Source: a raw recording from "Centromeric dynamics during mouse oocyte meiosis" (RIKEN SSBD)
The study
A collection of confocal time-lapses of mouse oocytes in meiosis, on SUMO, PIAS ligases, Sgo2 and PP2A at centromeres, and on centromeric cohesion.

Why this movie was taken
It is one of several recordings of oocytes expressing mNeonGreen-PIAS(dn)-Rec8f(nc)-CENP-C, dominant-negative PIAS tethered to kinetochores through what is, by its name, a non-cleavable Rec8 fragment; others in the set use the cleavable version (Rec8f). The purpose of the comparison is not stated. Left panel: fluorescence, a maximum projection of 10 planes 2.6 µm apart; green is the mNeonGreen fusion, magenta is H2B-mCherry (chromosomes). Right panel: transmitted light, middle plane only. 0.119 µm per pixel, field about 30 µm. 161 frames about 5.86 min apart, 0 to 937.1 min; the stage at the first frame is not recorded. Depth is lost in the projection. Jumps of the whole field are probably the microscope re-centring. Images are smoothed, gamma 0.8, with one fixed contrast per channel, so a weak channel can show mostly background; bleaching is uncorrected. One frame is missing and is black. The recording was not selected for its content and may be uneventful.

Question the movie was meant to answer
Where is the tethered fusion signal over time, if it is detectable, and how do the chromosomes behave in an oocyte expressing it?

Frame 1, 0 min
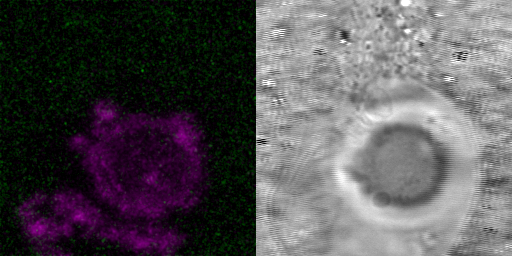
The oocyte is still in prophase I arrest, its nucleus (germinal vesicle) intact. Transmitted light shows a large, smooth nucleolus about 11 µm across inside a clear nucleoplasm with a curved boundary, and granular cytoplasm beyond. H2B-mCherry marks chromatin wrapped around the nucleolus as an uneven shell, with further clumps at its edge and away from it. This resembles the surrounded-nucleolus configuration, which in other work is typical of oocytes competent to mature, although the separate clumps make that uncertain. No individual bivalents can be resolved.

On resumption, the nuclear envelope normally breaks down, chromatin condenses into bivalents and a spindle assembles. Rec8 cohesin holds each bivalent together. At anaphase I separase cleaves arm Rec8, while Sgo2-PP2A protects centromeric Rec8 so that sister chromatids stay paired until meiosis II.

Here CENP-C should carry dominant-negative PIAS to kinetochores, probably to impair SUMO ligation there. The cleavable Rec8 linker was presumably designed to let separase release PIAS(dn) at anaphase I; the non-cleavable one should keep it attached.

The mNeonGreen fusion shows no foci on chromatin. Its dim signal over the nucleus is only about a fifth of that over the cytoplasm, so the fusion, if already made, is largely shut out of the nucleus; some of the cytoplasmic signal could be autofluorescence.

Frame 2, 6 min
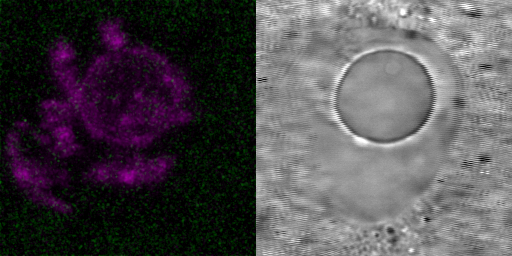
The oocyte remains in prophase I arrest or just ahead of envelope breakdown. Its nucleus is still closed, with an oval border about 23 µm long separating smooth nucleoplasm from granular cytoplasm. The nucleolus looks sharper and rounder, but it and the chromatin shifted together and the focus changed, so this is probably re-centring rather than nuclear remodelling.

With more of the nucleus in view, H2B-mCherry shows chromatin in two places: a shell around the nucleolus, and thick strands and clumps extending away from it, including an arc that appears to follow the nuclear border. This weakens my earlier surrounded-nucleolus reading. The arrangement could be intermediate, or chromatin beginning to condense before envelope breakdown; 6 minutes cannot separate these, and no bivalents are resolved.

The mNeonGreen fusion still forms no kinetochore-like foci above the speckle, so PIAS(dn) recruitment remains undetected, not excluded.

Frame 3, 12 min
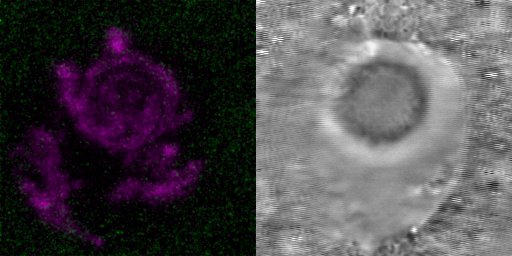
The oocyte still holds its germinal vesicle closed: smooth nucleoplasm meets granular cytoplasm along a continuous curve on the best-focused side, so envelope breakdown is not visible. The nucleolus now has a smaller, ragged dark outline, as it might if it were starting to disassemble. However, the H2B-mCherry shell around it keeps roughly its earlier diameter, so the single transmitted plane is more likely cutting off the nucleolar equator, perhaps through its chromatin-coated surface.

Chromatin away from the nucleolus has moved by several micrometres while the nucleolus barely moved, so whole-field re-centring cannot explain it all. The peripheral strand still tapers along the nuclear border, suggesting chromatin attached to or lying against the envelope. The nucleus may have rotated or changed shape, or the stack may be sampling a different depth. The strands remain thick and diffuse, with no resolved bivalents, so condensation is not established.

The mNeonGreen fusion still shows no kinetochore-like foci.

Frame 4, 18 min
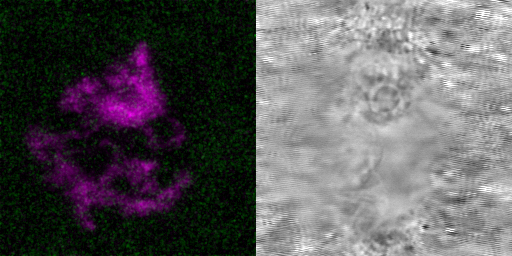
The nucleolus is very probably disassembling, a sign that the oocyte is leaving prophase arrest. In transmitted light the 11 µm body is gone, leaving concentric rings about 6 µm across, perhaps a remnant. Refocusing alone is unlikely, because the H2B-mCherry shell, projected through about 23 µm of depth, has also collapsed into a smaller, brighter, angular mass. Chromatin that coated the nucleolus is probably falling inward as its support dissolves, perhaps while condensing. All of this happened within one 6-minute interval: the blurred nucleolar outline at 12 min looked the same at 0 min and was probably focus.

The nuclear envelope has probably opened, or at least become leaky, since 12 min. The sharp curved border is no longer traceable, and the fusion's soluble signal over the nuclear area has risen from about a fifth to about two thirds of the cytoplasmic level, as expected when cytoplasm and nucleoplasm mix. Peripheral chromatin still spans the former nuclear area as a loose network, without resolved bivalents.

The mNeonGreen fusion forms no kinetochore-like foci yet, so it seems to enter the nuclear space before it visibly binds centromeres.

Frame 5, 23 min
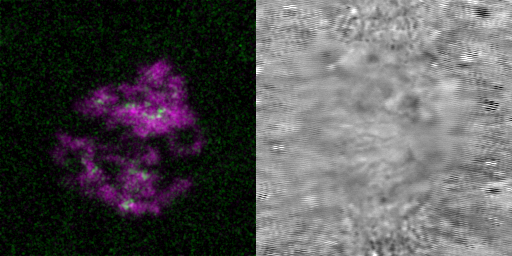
The fusion has now reached chromatin: mNeonGreen forms about ten small foci or clusters, resolvable into some 20 spots, where there were none 6 minutes ago. Several lie in a row in the chromatin mass around the former nucleolus, and others sit on separate peripheral clumps. Because the CENP-C part should bind centromeres, these are probably centromeres or clusters of them. Twenty bivalents would carry 40 sister-kinetochore pairs, so many must be clustered, overlapping in projection or too dim to see.

The order of events suggests that the fusion was kept in the cytoplasm until the envelope opened: its soluble signal was largely excluded from the nucleus to 12 min, partly entered by 18 min, and is now even across the former nuclear area, with the foci following entry. A cell-cycle-triggered change in binding could contribute. Rising expression is a poorer explanation, because the cytoplasmic signal has hardly changed.

Envelope breakdown is therefore very likely to have begun between 12 and 18 min. No nuclear border can be traced, the nucleolar rings are gone, and the formerly smooth nucleoplasm looks textured. H2B-mCherry chromatin has drawn in slightly, from about 23 to 19 µm in its long dimension, and become clumpier, consistent with condensation, but individual bivalents remain unresolved.

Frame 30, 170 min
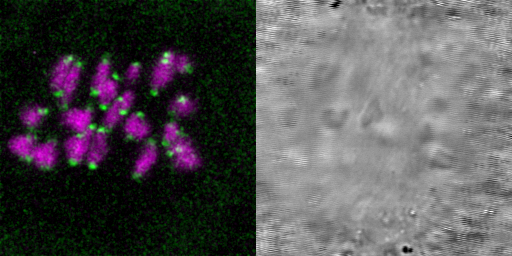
The oocyte has progressed to prometaphase I, and its chromosomes are probably being organised by a growing bipolar spindle. Chromatin first drew together, and by about 53 min bivalents were stacked in a narrow mass with many centromeres clustered inside it. By 76 min they had spread apart, by about 146 min they formed a loose ring, and now they make a broad band about 23 by 15 µm. Around 15 to 18 bodies are distinguishable, some probably overlapping among the expected 20.

The fusion loaded quickly: its foci were near full brightness by about 76 min and have changed little since. At 41 to 53 min it also lit whole bivalents, arms included; that arm signal has since fallen close to background. The protein may bind chromatin broadly on entry and then be restricted to centromeres. The foci now sit at the ends of bivalents, where centromeres of telocentric mouse chromosomes should lie, supporting the centromeric reading.

Several bivalents are elongated along a similar axis with foci at opposite ends, as expected when homologous kinetochores are pulled toward opposite poles. Alignment is incomplete. Microtubules are unlabelled, and rotation could contribute. Homologues still appear joined, so tethered PIAS(dn) has not visibly prevented condensation or this early orientation.

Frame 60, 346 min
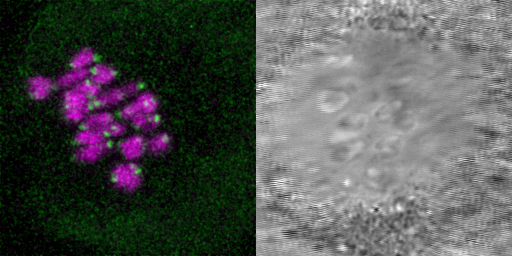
The oocyte is now in late prometaphase or metaphase I, with its bivalents gathered more tightly but not into a flat plate. The chromosome group has contracted from about 23 by 15 µm to an oblique band roughly 17 by 9 µm. Several bivalents lie across the band, with fusion foci at opposite ends, as expected if homologous kinetochores are pulled toward opposite poles while chiasmata and arm cohesion hold them together. Transmitted light shows a granule-free zone with faint streaks roughly along that direction, probably the spindle excluding organelles. One chromatin body remains off to one side, perhaps an unaligned bivalent; a univalent cannot be excluded.

The kinetochore foci are dimmer than at 170 min, while the surrounding cytoplasm is slightly brighter. Bleaching with continued synthesis, weaker binding, or depth could explain this. Homologues have not separated about 5.4 hours after probable envelope breakdown, which is not by itself a delay; in other work anaphase I often comes later. The non-cleavable linker therefore remains untested.

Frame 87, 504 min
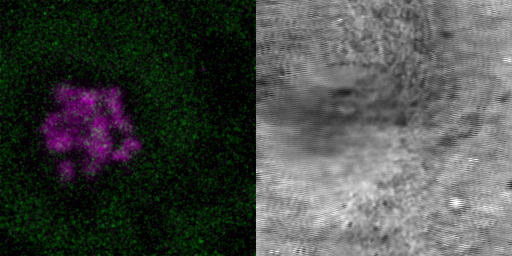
The oocyte has been through anaphase I and is now entering meiosis II. Bivalents were still joined at 410 min, about 6.5 hours after the fusion first marked chromatin. At 416 min they had resolved into many smaller bodies, and by 422 min two sets lay about 12 µm apart, with some 21 and 16 bodies distinguishable, close to 20 each. By 428 min the sets were 18 µm apart and one was leaving the imaged depth. Homologues separated within about 12 minutes, as expected once separase cleaves arm cohesin. So near-normal a number suggests that sister chromatids travelled as pairs; one body between the sets at 422 min could be a lagging chromosome.

The set that stayed in view packed into a compact mass about 7 by 9 µm by 463 min. From about 492 min it loosened, and by 504 min it is a gapped network about 12 µm across, as expected when chromosomes leave telophase I packing directly for meiosis II. Cytokinesis itself is not visible.

The fusion sat on both sets at 422 min, with foci only slightly weaker than just before separation, and was clear on the compact mass at 463 to 480 min. It therefore stayed on segregating chromosomes, as the non-cleavable linker predicts, though this alone does not show that the linker is the reason. The foci are barely distinguishable by 504 min, but H2B-mCherry has dimmed too, so depth probably explains much of that.

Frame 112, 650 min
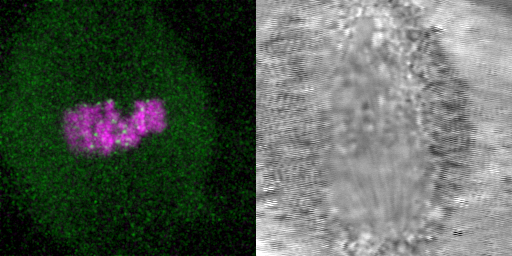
The chromosomes are now held on a well-formed bipolar spindle in what is very probably metaphase II, since anaphase I separated the homologues about 230 minutes ago. After 504 min the packed set came apart, and by about 527 to 545 min single bodies were scattered over 20 to 25 µm, a prometaphase II. They congressed, and the last outlying bodies had joined the plate by about 590 min. At 545 to 562 min a compact H2B-mCherry mass lay beyond the edge of the fluorescent cytoplasm, probably the sister set in the first polar body. The cytoplasm around the spindle looks only about 26 µm wide, so a large polar body as the tracked cell is not fully excluded.

H2B-mCherry now forms a ragged band about 12 by 6 µm, crossing a granule-free barrel roughly 25 µm long. Fine streaks run nearly perpendicular to the band, probably microtubule bundles. For at least the last 23 minutes, chromosome arms have shifted in and out of the band without it splitting, so no anaphase II is visible.

The fusion foci sit inside the band and along its edges. They are clearer than at 504 min and H2B-mCherry is brighter, so the fading then was probably depth rather than loss of the fusion. Their presence after anaphase I fits a linker that separase did not cut, although they are much fainter than in prometaphase I.

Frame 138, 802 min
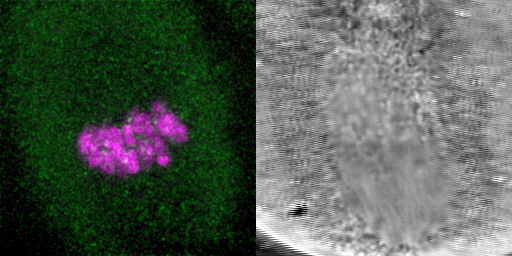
The oocyte is still holding a metaphase spindle about 13 hours after probable envelope breakdown and more than 6 hours after anaphase I, which fits metaphase II arrest. H2B-mCherry forms a ragged band about 13 by 6 µm across the granule-free spindle, close to its size at 650 min. Over the last 23 minutes, chromosomes or their arms protrude a micrometre or two and settle back within about 6 minutes, consistent with chromosomes under balanced pulling forces or a rocking spindle, and never part into two sets.

In one half of the band, chromosome bodies lie on either side of a narrow gap, with several fusion foci near it. Centromeres facing inward with arms outward would fit joined sister pairs in metaphase II, but overlap in projection prevents a firm reading. One spindle pole now lies near the cell edge, as is usual for the cortical spindle of an arrested egg.

The foci are about as strong as at 650 min, while the cytoplasmic signal is slightly higher. The fusion therefore still occupies some kinetochores and shows no further loss during the arrest.

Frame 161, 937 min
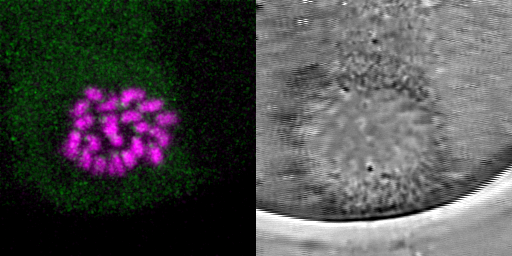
The oocyte is still holding its chromosomes in metaphase II about 15 hours after probable envelope breakdown, and the plate is now seen nearly face-on. The H2B-mCherry band has become a disc about 13 by 10 µm, inside a rounded granule-free zone instead of the long barrel of 802 min. Spindle tilting, mostly between about 825 and 860 min, explains both changes better than plate breakdown, and over the last 23 minutes the chromosomes only jostle.

Roughly 20 to 23 compact bodies are resolved, many elongated and arranged around the centre. After the anaphase I at about 420 min, this is the number expected for 20 sister pairs, not about 40 single chromatids, so widespread loss of centromeric cohesion is unlikely, although one or two single chromatids could hide among them.

Faint fusion foci remain, several at inward-facing ends, which fits centromeres of metaphase II sister pairs. They are no weaker than at 650 min, so the non-cleavable fusion has stayed at some kinetochores for more than 8 hours after separase must have acted.

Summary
A mouse oocyte leaves prophase arrest by dissolving its nucleolus and nuclear envelope, condensing bivalents and aligning them on a spindle; separase then cleaves arm cohesin. Here the germinal vesicle was intact to 12 min, with the fusion largely excluded. By 18 min the nucleolus had collapsed and the fusion was entering the nuclear area, and at 23 min it first marked chromatin, so envelope breakdown began between 12 and 18 min. Bivalents were compact by 53 to 76 min, formed a ring and then a band, and had gathered on a probable spindle by 346 min. Anaphase I came at 416 to 428 min: about 20 bodies moved each way, 12 and then 18 µm apart. One set packed tightly by 463 min, loosened from 492 min, scattered around 527 to 545 min and formed a metaphase II plate by about 590 min; a compact outside mass at 545 to 562 min was probably the polar body's chromatin. The plate held to 937 min, ending face-on with about 20 to 23 bodies.

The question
Largely answered for this oocyte. The fusion is cytoplasmic at first, appears on chromatin at 23 min, briefly coats chromosome arms at 41 to 53 min, and is brightest at centromere-like foci from about 76 to 170 min. The foci weaken gradually by anaphase I, remain on both separating sets, are clear on the packed set, and persist at about 40% of peak contrast through metaphase II. Chromosomes condense, orient, divide once and arrest in about 20 units, so tethered PIAS(dn) did not visibly block meiosis I or scatter single chromatids. Whether the linker matters is not shown: in the cleavable-linker recordings I examined foci also persist after anaphase I, only slightly weaker (about 25 to 40% of peak contrast). No oocyte without PIAS(dn) appears, so no PIAS effect can be assigned.

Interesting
1. The fusion's signal over the nucleus was about a fifth of the cytoplasmic level until 12 min, two thirds at 18 min and equal at 23 min, when foci appeared. Foci also followed nucleolar collapse within about two intervals in three other recordings, with either linker. PIAS may therefore be inhibited at centromeres only after breakdown. Fairly sure; part of the cytoplasmic signal may be autofluorescence. Test with a nuclear-localisation version in oocytes held in arrest.

2. The fusion lit whole bivalents at 41 to 53 min and then left the arms while the centromere foci stayed bright. Excess CENP-C fusion may bind chromatin broadly and be displaced as kinetochores mature. If so, PIAS(dn) acts briefly on arms as well as centromeres. Moderately sure. Test with mNeonGreen-CENP-C alone and with lower expression.

3. About 20 units remain together more than 8 hours after anaphase I. In other work the two chromatids of such dyads are held by cohesin between their pericentromeres (PMC8629431), so that protection probably worked here. One cleavable-linker oocyte instead had bodies scattered well away from its later plate, but one oocyte cannot establish a difference. Test with chromosome spreads counting kinetochores per body in many oocytes of each version, beside controls without PIAS(dn).

